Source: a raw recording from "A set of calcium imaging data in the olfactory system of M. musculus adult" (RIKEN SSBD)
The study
Two-photon GCaMP imaging in living adult mice of sensory neurons, their axon terminals in olfactory bulb glomeruli, and mitral/tufted cells. The collection compares activity during nasal airflow (natural breathing, artificial sniffing or continuous flow) and during odors at several dilutions.

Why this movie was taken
It is one trial of a series with valeraldehyde or benzaldehyde (1:100) under periodic or continuous airflow. Here it is valeraldehyde 1:100 with periodic airflow, one artificial sniff per 0.6 s (inferred). The tissue is olfactory bulb, mitral/tufted cells, probably dendrites in glomeruli (inferred). GCaMP variant and genotype are not given. Both panels show the same 509 x 24 µm strip, 0.66 µm per pixel. Top: fluorescence (gray). Bottom: dF/F against the mean of 47-52 s; black no change, red +30%, yellow +80%, white +150% or more, blue -25%, cyan -50%. Frames are 0.106 s apart, each the mean of 3 scans, from 47.0 to 68.8 s of a 76 s recording. Odor onset, about 54 s, is inferred from other trials; its end is unknown. dF/F is blurred (4 µm), without offset subtraction; there is no motion or bleaching correction.

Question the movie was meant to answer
Does calcium signal change with the sniff cycle and with the odor, and if so when, where and in which direction?

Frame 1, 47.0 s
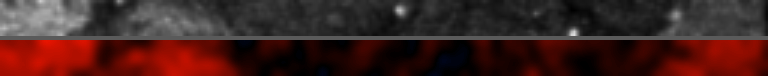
Mitral and tufted cells, the output neurons of the olfactory bulb, probably contribute most of the GCaMP signal here through their apical dendrites. In the mouse, each cell sends its main tuft into one glomerulus, where axons of sensory neurons sharing one odorant receptor release glutamate onto it. Local interneurons then shape that excitation and can suppress it. In other work, sensory neurons and mitral/tufted cells follow the sniff rhythm even without odor, at least partly because airflow is sensed mechanically [PMC7378796], so sniffing alone can drive the bulb rhythmically. The experiment asks how valeraldehyde, drawn in by artificial sniffs every 0.6 s, changes that drive.

Before the inferred odor onset, some of this tissue is already active. Two neighbouring regions of brighter neuropil at one end of the strip, and a third at the other, hold calcium roughly 15-25% above their 47-52 s average. The one that lies wholly inside the strip is about 75 µm across, and the two cut off by its ends show at least 55 µm, which fits glomeruli packed with dendritic tufts. The dimmer tissue between them stays near its average, as do its small bright spots, perhaps cell bodies or thick dendrites, so the elevation is not a uniform brightening. These glomeruli are probably near the peak of an airflow response, though spontaneous activity could look the same; only the following frames can show whether it repeats with each sniff.

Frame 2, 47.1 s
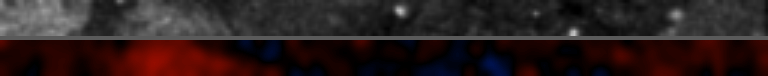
The glomeruli are losing their elevated calcium, and not in step. In about 0.1 s the endmost one falls from roughly 23% above its average to nearly the average itself, and the one at the opposite end drops from about 17% to 4%. The neighbour of the endmost glomerulus lags behind, still near 14%. The bright cell-body-like spots have not moved, so tissue motion is an unlikely cause.

Excitation of the first tufts has probably ended, letting pumps and exchangers clear calcium, while the neighbour's drive lasts longer or began later. In other work, mitral and tufted cells lock to different phases of the sniff [PMC7378796], and sensory timing and local inhibition could set them; inhibition could also be cutting these responses short. So fast a fall fits a brief, sniff-length transient better than slow spontaneous drift, but repetition is still needed. The small dips in the dim tissue between are probably noise.

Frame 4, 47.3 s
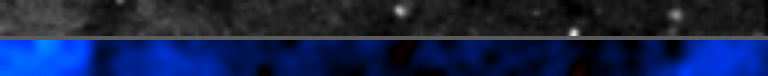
Calcium keeps draining from the glomerular tufts, and all three glomeruli now sit below their average. The endmost leads again, reaching about 18% below at 47.2 s and roughly 30% below now; the opposite one reaches about 20% below. The neighbour, still clearly raised at 47.1 s, crosses its average just after the endmost, by less than one 0.1 s frame, and is now about 16% below, so the stagger persists through the decline.

Falling below average need not mean inhibition beneath rest: the 47-52 s reference probably includes several sniff responses, so the trough between them would read negative. Fading glutamate release and calcium extrusion could explain the fall, though local interneurons may be hastening it. The tissue between dips only slightly, perhaps from weakly driven dendrites or out-of-focus glomerular light, while the bright spots hold steady, arguing against a global loss of signal. If sniffs drive this, calcium should soon rise again.

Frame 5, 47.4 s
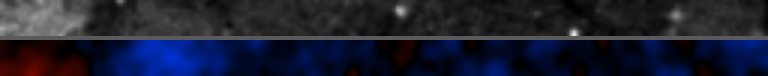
The endmost glomerulus has been excited again: calcium in its tufts jumps from roughly 30% below average to about 5% above within one 0.1 s frame, stopping sharply at the border with its neighbour. The rise is steeper than the preceding three-frame fall, as expected if many dendrites admit calcium together and then clear it more slowly. A fresh volley of glutamate from sensory axons probably depolarizes the tufts, opening NMDA receptors and voltage-gated calcium channels, with spikes spreading back into the dendrites adding more.

The opposite glomerulus is recovering too, to about 5% below its average, while the neighbour remains about 14% below, deepest in its core. It was late to fall and is now late to rise, so the stagger looks like a true phase difference, from later sensory input or local inhibition, rather than just slower clearance. This rebound, before odor, supports sniff-driven rhythm, though one cycle cannot prove it.

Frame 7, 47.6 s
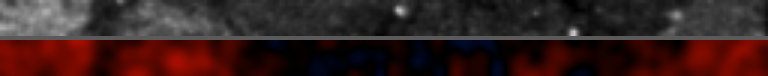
The second wave of excitation has now swept through all three glomeruli, each in its turn. The endmost one peaks first, with tuft calcium about 30% above average at 47.5 s, and has already lost roughly half of that by 47.6 s. Its neighbour swings from about 14% below to 9% above in one 0.1 s frame, then keeps climbing to about 16% while the endmost declines. The opposite glomerulus tops out near 16% at 47.5 s and eases slightly.

Opposite changes in adjoining glomeruli cannot come from a shared shift in focus or brightness, and they confirm a lag of between half and one frame, about 0.05-0.1 s. The neighbour's tufts are probably driven by sensory axons that fire later in the sniff, or are held back at first by periglomerular inhibition. High calcium returns about 0.5-0.6 s after the first peak, matching the inferred sniff interval, although that peak may have preceded 47.0 s. The tissue between stays near average, so the drive remains largely confined to glomeruli.

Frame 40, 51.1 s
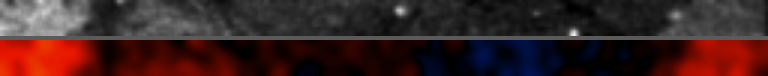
The glomeruli are still cycling with the airflow, and the odor has probably not yet arrived. Calcium in the endmost glomerulus peaks near 30% above average at 50.5 s, bottoms out about as far below at 50.9 s, and peaks again at 51.1 s. Since the 47.5 s peak, 3.6 s have passed, six 0.6 s intervals, so spontaneous activity becomes an unlikely explanation, although no airflow trace confirms the link.

The neighbour again peaks one frame after the endmost, at 50.6 s, and is still about 12% below average at 51.0 s when the endmost has already recovered. A stable lag suggests that each glomerulus's sensory input and local inhibition set its phase reliably. Each rise takes about two frames and each fall about four, consistent with brief calcium entry followed by slower clearance and sensor decay. Swings of similar size show little adaptation to repeated sniffs, giving a steady baseline for judging the odor.

The usually quiet tissue between is not wholly silent: at 49.3 s a glomerulus-sized patch of it rises to about 17% for two or three frames and does not repeat on the next sniff, so intermittent excitation occurs here without odor.

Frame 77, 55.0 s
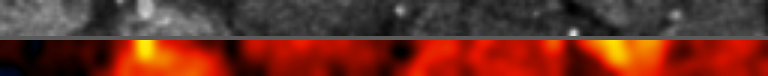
Valeraldehyde has probably reached the nose, and the bulb now answers the sniff with a much larger, wider excitation. At 54.4 s the three known glomeruli still dip below average as before; by 54.6 s the endmost's neighbour has leapt to about 100% above, and it peaks near 125% at 54.7 s. A previously quiet glomerulus-sized region beside the opposite glomerulus starts at 54.5 s and reaches roughly 145%, and the opposite glomerulus itself climbs to about 80%. The endmost, formerly the leader, now trails its neighbour and peaks at only about 65%, so odorant receptor tuning probably outweighs airflow sensitivity in setting strength and timing.

The dim tissue between, which I took for weakly driven dendrites or stray light, now looks like at least two glomeruli with separate borders: one jumps to about 55-60% at 54.7 s, the other reaches only about 35%. A cell body or thick dendrite in the neighbour lights up one frame after its surrounding tufts, peaking near 145% at 54.8 s, and is still near 80% at 55.0 s. One sniff after the trough, most tufts remain above average, so calcium has not fully cleared, but the endmost is already back at its average.

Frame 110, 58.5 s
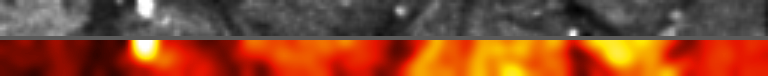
Valeraldehyde still drives the bulb several sniffs after the first odor response, and the excitation keeps its 0.6 s rhythm rather than becoming a plateau. The endmost glomerulus swings from about 20% below average at 58.1 s to about 65% above at 58.3 s. Its neighbour dips slightly below average before reaching roughly 80%, so calcium does clear from these tufts between odor sniffs. The neighbour now peaks in the same frame as the endmost, having lagged before odor; stronger receptor input probably reaches threshold sooner.

The odor-recruited glomerulus still peaks near 130% but remains about 35% above average at the trough. In the tissue between, the glomerulus nearest the neighbour answered weakly on the first odor sniff, surged to about 90% on the second at 55.4 s, and has since settled near 50%. It peaks around 58.4 s, a frame after the others, perhaps through weaker sensory drive or early inhibition.

The cell body or thick dendrite in the neighbour fell back to about 50% at 55.7 s, then climbed: its troughs rise from sniff to sniff, and by 58.1 s even the trough is near 150%. It is probably accumulating calcium across sniffs, although display clipping now hides its rhythm.

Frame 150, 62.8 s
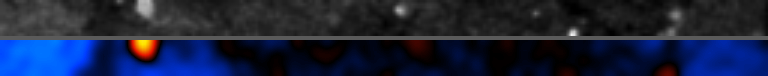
Valeraldehyde has probably left the nose by about 60.6 s: the last odor-sized responses peak at 60.1 s, and on the next sniff the odor-recruited glomerulus and the tissue between simply decay, then stay near their averages. Adaptation alone could also shrink responses, but would less readily abolish so many together.

The airflow response itself is then depressed in all three original glomeruli. Around 61-62 s the endmost one cycles only between about 42% and 12% below average, half its pre-odor swing; its neighbour's swing is also halved, and the opposite one barely regains its average. Recovery is unequal. By 62.5 s the opposite glomerulus reaches about 14% above with a full swing, while the endmost and its neighbour only just approach their averages, the neighbour one frame later at 62.6 s, so its lag has returned. That difference makes bleaching or lost focus an unlikely sole cause. Probably, adapted sensory axons or lingering inhibition weaken excitation; in other mice, glomeruli excited by an odor are suppressed after it ends [PMC13066794].

The cell body or thick dendrite is losing calcium slowly, from above 145% at 60.5 s to about 70% at 62.8 s, with small bumps at each sniff, consistent with slow clearance or fading firing.

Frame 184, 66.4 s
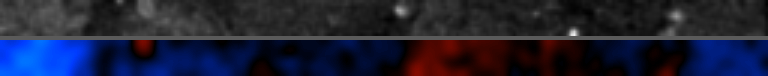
The original glomeruli are regaining their airflow response after odor, but not all fully. The endmost one again climbs above its average, to about 9% at 66.0 s, where at 62.5 s it had not quite reached it. Its trough stays near 40% below, so its mean calcium remains low, perhaps from lingering inhibition, adapted axons or some bleaching. The neighbour peaks one frame later at about 6%, so the pre-odor lag persists, while the opposite glomerulus reaches about 20%, at least its pre-odor peak. At that glomerulus's edge, a small bright structure, perhaps a cell body or dendrite, now rises to about 35% on each sniff, several times its pre-odor peak, so some elements gain airflow drive as others lose it.

The odor-driven cell body or thick dendrite has fallen from about 75% to roughly 0-25%, which favours slow clearance or fading firing over lasting activation.

A patch in the tissue between rises to about 10% by 66.4 s, as the original three are falling. Its sharp edge and few-frame build-up argue against noise, although it is faint. It was slightly below average one sniff earlier and resembles the isolated 49.3 s event, so this is probably intermittent excitation rather than a stable late-phase response.

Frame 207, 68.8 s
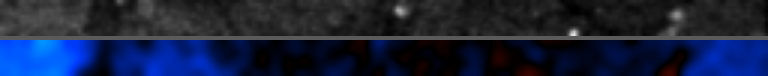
The bulb has settled back into its sniff rhythm, although the endmost glomerulus still runs at lower calcium. From a trough near 38% below average at 68.3 s, it peaks about 12% above at 68.5 s, slightly higher than at 66.0 s. Its swing is back to about four fifths of the pre-odor size, so recovery is slow rather than stalled; what persists is mainly a downward shift. Lasting inhibition or reduced axonal drive could cause it, perhaps with some bleaching. The opposite glomerulus swings from about 20% below to 20% above, at least its pre-odor size, so uniform bleaching alone cannot explain the difference.

The neighbour again peaks one frame after the endmost, at about 5%, so its phase has survived the odor, though its peak stays below the pre-odor 16%. Its odor-driven cell body or thick dendrite no longer stands out, consistent with calcium clearance.

The intermediate patch raised at 66.4 s shows no clear rise this sniff, supporting an intermittent event. The small bright structure at the edge of the opposite glomerulus still reaches about 30% at 68.6 s and holds above 20% at 68.7 s, after the surrounding tufts have fallen, suggesting longer firing or slower clearance in a cell body or dendrite.

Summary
Mitral and tufted cells, probably the main signal source here, receive glutamate from sensory axons in glomeruli. Each sniff admits calcium into their dendrites, which then clear it. From 47.0 to about 54.4 s, three glomeruli cycled every 0.6 s, the endmost between about 30% above and below average, the other two by about 15-20%, with the endmost peaking one frame ahead of its neighbour.

At about 54.5 s, valeraldehyde probably arrived. Activity spread into previously quiet tissue, and one recruited glomerulus reached about 140%. It shows only faint fluctuations before odor, then ten strong responses 0.6 s apart, losing only about a tenth of their strength. Its calcium stayed raised between them and returned to average by about 61 s. One in-between glomerulus peaked on the second odor sniff, then weakened.

Just after odor, airflow responses shrank in all three original glomeruli. The opposite one recovered by about 62.5 s; the endmost regained about four fifths of its swing but stayed shifted downward, from about 38% below to 12% above at 68.3-68.5 s. An odor-driven cell body or thick dendrite lost its calcium over several seconds.

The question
Yes: calcium changes with both sniff and odor. Before odor, three glomeruli rise and fall every 0.6 s (47.0-47.6 and 50.5-51.1 s), with a reproducible lag between two of them. No airflow trace is recorded here, but in two trials with continuous airflow this rhythm is absent, so airflow pulses very probably drive it. Odor mainly increases calcium from about 54.5 to 60.5 s, recruiting extra glomeruli in rhythmic peaks (54.4-55.0 and 58.1-58.5 s). Those peaks need not be set by the sniff alone: under continuous airflow the odor response still pulses every 0.6 s, probably because delivery is pulsed. Afterwards, the recruited glomerulus returns near average and the original three fall lower (61-62 s). Values below average do not prove inhibition, since the reference averages whole sniffs. A repeat trial shows the same pattern. In a benzaldehyde trial, the in-between tissue is strongly excited while the endmost glomerulus falls, so direction and place depend on the odor.

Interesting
1. Airflow responses are depressed after odor, and glomeruli recover at different rates: the opposite within about 2 s, the endmost incompletely by 68.5 s. The repeat trial agrees, so I am confident of the difference, but not the cause. Lingering interneuron inhibition or adapted axons could do this selectively, and local bleaching may add. Test with odor-free trials of equal length, axon imaging and local GABA receptor block.

2. One cell body or thick dendrite stays active longer than its surrounding tufts: still about 70% above average at 62.8 s, almost two seconds after the recruited glomerulus recovered. It builds up across odor sniffs and fades over about 3-4 s, in the repeat trial too; under continuous airflow it fires mainly on the first odor pulse, so airflow pulses may sustain it. Its identity is uncertain; it could keep firing or clear calcium slowly. Targeted electrical recording with calcium imaging would separate these.

3. Odor changes timing between adjoining glomeruli. The endmost leads before odor, trails on the first odor sniff, peaks together with its neighbour at 58.3 s, then leads again. Stronger receptor input may advance the neighbour, so phase could carry odor information. The repeat trial shows the same sequence, although the shifts are at most one frame. Faster imaging across concentrations, with an airflow trace, would test it.

